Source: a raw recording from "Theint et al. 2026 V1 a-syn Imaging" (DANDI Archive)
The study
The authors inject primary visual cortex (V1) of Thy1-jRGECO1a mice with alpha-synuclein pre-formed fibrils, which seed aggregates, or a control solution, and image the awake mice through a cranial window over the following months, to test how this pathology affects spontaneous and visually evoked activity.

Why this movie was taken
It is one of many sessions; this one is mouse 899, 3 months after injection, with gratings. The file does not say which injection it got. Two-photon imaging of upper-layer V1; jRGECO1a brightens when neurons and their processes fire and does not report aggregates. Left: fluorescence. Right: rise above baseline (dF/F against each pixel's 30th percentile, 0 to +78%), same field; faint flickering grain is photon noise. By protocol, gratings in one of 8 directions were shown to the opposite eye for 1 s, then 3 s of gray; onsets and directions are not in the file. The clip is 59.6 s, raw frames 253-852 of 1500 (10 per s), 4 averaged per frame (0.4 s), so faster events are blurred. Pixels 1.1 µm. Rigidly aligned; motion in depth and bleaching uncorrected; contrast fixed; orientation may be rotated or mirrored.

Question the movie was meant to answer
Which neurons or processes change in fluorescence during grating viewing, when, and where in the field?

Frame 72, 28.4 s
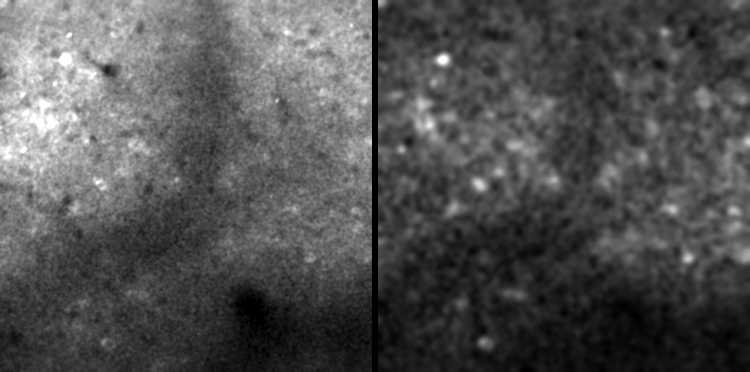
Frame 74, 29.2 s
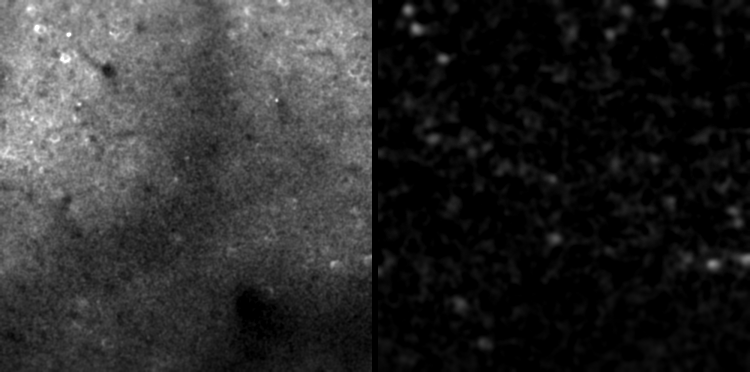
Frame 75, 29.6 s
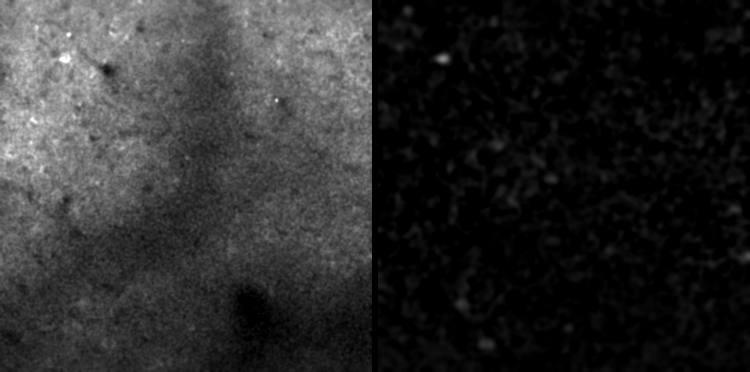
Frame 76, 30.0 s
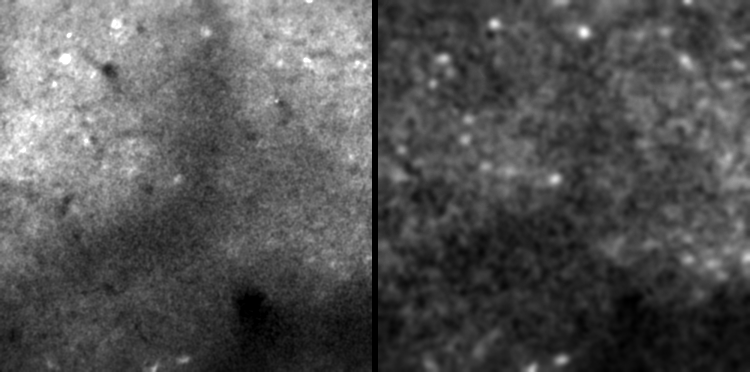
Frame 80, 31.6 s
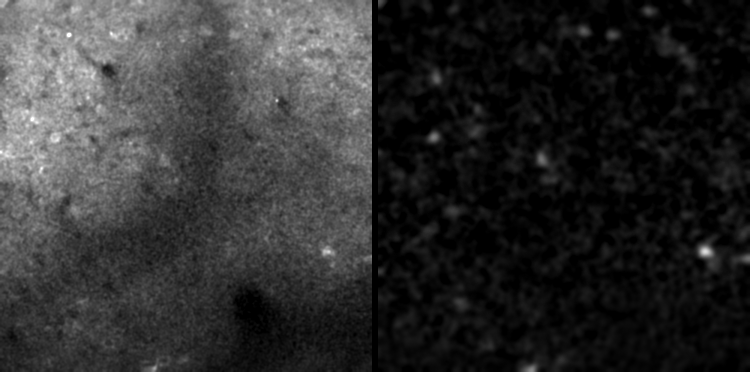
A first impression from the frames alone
An off-rhythm ensemble at 28.4 s is re-expressed in the first moment of the 58.0 s burst. Seen: the 28.4 s burst falls about 2 s after the 26 s one and rises across the field while the edge pair stays silent. Its disc-like leader and a second soma, bright at 28.8 s, are both bright in the same places at 58.0 s. The disc is also active off rhythm at 20.4 s, when cells near the opposite edge light up, and cells near that edge are active again at 58.0-59.2 s. Inference: this could be an arousal, movement or internally generated assembly that can add to a grating response. The background does not explain an assembly that excludes the most reliable visually timed cells.

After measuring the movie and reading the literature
Off-beat V1 burst is real; recurrence unproven
A burst of visual-cortex activity between gratings was real and left the most reliable grating-driven cells quiet, but only 5 of its 14 cells fired again in a burst 30 seconds later, and whether that is more than chance depends on how it is tested.

What cannot be tested comes first. Running, pupil and stimulus logs are not supplied, the same cells were not found in the mouse's other movies, and the one test of recurrence gives different answers under different nulls. The cause of the burst, and whether its cells form an assembly, remain open.

What is seen is clear. Gratings reach this patch of visual cortex every 4 s, and one lower-edge soma answers 14 of 15. Of nine large peaks, eight follow that rhythm; the one at 28.4 s does not. The image neither slips nor visibly defocuses then, and the lower edge pair stays silent. The first reader saw this correctly, and the two named somata are bright at both times. But the second soma, not the disc, rises first, the disc is active in 26 of 150 frames, and the two opposite-edge cells of 20.4 and 58 s are silent at 28.4 s.

Five of the burst's 14 cells fire again at 58.0 s. Given each cell's rate over the clip, 2.6 are expected (p=0.07-0.18 across thresholds). That null is conservative: leaving out the tested windows, 1.7 are expected and p=0.011, with 3 of 5 detection settings below 0.05. This speaks for recurrence. Against it, the excess fades when the global signal is removed (3 of 12, p=0.16) or the two named somata are left out (3 of 12, p=0.10), and 51.2 s matches as well. I put a specific recurring group at about 15-20%.

The 26.0 s grating is a competing partner for 58.0 s. All seven trial pairs 32 s apart are positively correlated, 12 of 13 pairs 8 s apart negatively, and the left-out test detects six of seven pairs 32 s apart. I infer a fixed order of eight directions, making 26 s and 58 s the same direction, though 58 s also resembles 14 s, which this does not predict.

Field-wide bursts occur in this mouse before a black screen, in another field three months later. No other trial shows a comparable late response, but the probable same-direction repeat lies beyond the excerpt. Awake V1 activity between gratings, including interstimulus and locomotion-linked cells, is described in PMC8376248, so the burst itself adds nothing new. I commit to an ordinary spontaneous burst, about 70%. The source paper could not be read, the record does not mention the event, and the injection is unknown, so nothing here bears on alpha-synuclein.

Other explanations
1. A specific internally generated group that recurs and adds to the grating response (about 20%). For: 5 of 14 cells, left-out p=0.011 (3 of 5 settings); disc-second soma correlation 0.38, 97th percentile of pairs, co-activity p=0.02, but chosen after looking. Against: p=0.07-0.18 under whole-clip rates, 0.16-0.37 after global regression, 0.10-0.26 (threshold 6) without the two named somata. Also nominally matched to 51.2 s (p=0.01; exploratory) and 20.4 s (2 cells, p=0.03; exploratory).

2. Delayed offset or rebound response to the 26 s grating (about 5%). Against: no other of 14 trials shows a comparable late burst (next largest 90.9 against 103.6). The probable same-direction repeat falls after the clip, so a direction-specific late response is untested.

3. Focus or registration artefact (about 5%). Against: frame 72 has shift 0.2 px, template correlation 0.695 (clip mean 0.700, SD 0.013) and dark-structure contrast -0.135, as in neighbours; simulated blur gives -0.111 and a simulated shift is recovered. For: brightness covaries with template correlation across the clip (r=0.76), and the spatial profile of the 28.4 s rise resembles the five evoked bursts somewhat less (0.70-0.85) than they resemble each other (0.84-0.94). Depth motion is not directly measured.

4. Exclusion of visually timed cells as a special property. None of the 10 most reliable cells exceeds 2.5 units at 28.4 s, but mean reliability does not differ between the 14 burst cells (0.11) and the rest (0.16; p=0.38). Grating-driven cells are expected to be quiet in gray.

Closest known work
Nearest: PMC8376248, passages opened. Awake mouse V1 layer 2/3 ensembles in spontaneous and grating-evoked activity, with neurons tuned to interstimulus periods or correlated with locomotion. Same: population activity between gratings. Differs: many repeats, measured running, tracking over days. Left as new: nothing established; one off-rhythm burst and an uncertain 5-of-14 overlap.

PMC11015011, passages opened: an interstimulus ensemble, and neurons inactivated by gratings. Same: cells active in gray while others are silent. Differs: tested over many trials.

PMC4537103, passages opened: delayed V1 reactivation after a flashed grating, lasting about 2 s. Differs: reliable late response; here 1 trial.

PMC8643497, passages opened: alpha-synuclein fibril mice, spontaneous and whisking-linked activity in somatosensory cortex. Differs: other area; this mouse's injection is unknown.

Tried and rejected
Circular-shift null (p about 0.001): rejected because it compares a burst with mostly quiet frames. Whole-clip rate null: kept but conservative, as the tested windows raise the rates. Left-out rate null: kept; it changed my first verdict from 'not supported' to 'cannot tell'. Removing the two named somata biases against recurrence, so it shows only how much rests on them. Focus and shift checks, offset response. Matching cells to the other mouse 899 movies failed. A first registration script failed on a library argument.

Processing: the right panel clips and divides by a 30th percentile, so traces came from the left panel with local background subtracted. Averaging 4 raw frames (0.4 s) cannot create a 28.4 s burst spanning two frames, but it blurs which cell led and can merge successive firing into one 'ensemble'. The 59.6 s excerpt of a 150 s recording offers one off-rhythm burst and at most two showings of each direction, and ends before the next test of a late response. A single plane with uncorrected depth motion leaves some brightness changes uncertain.

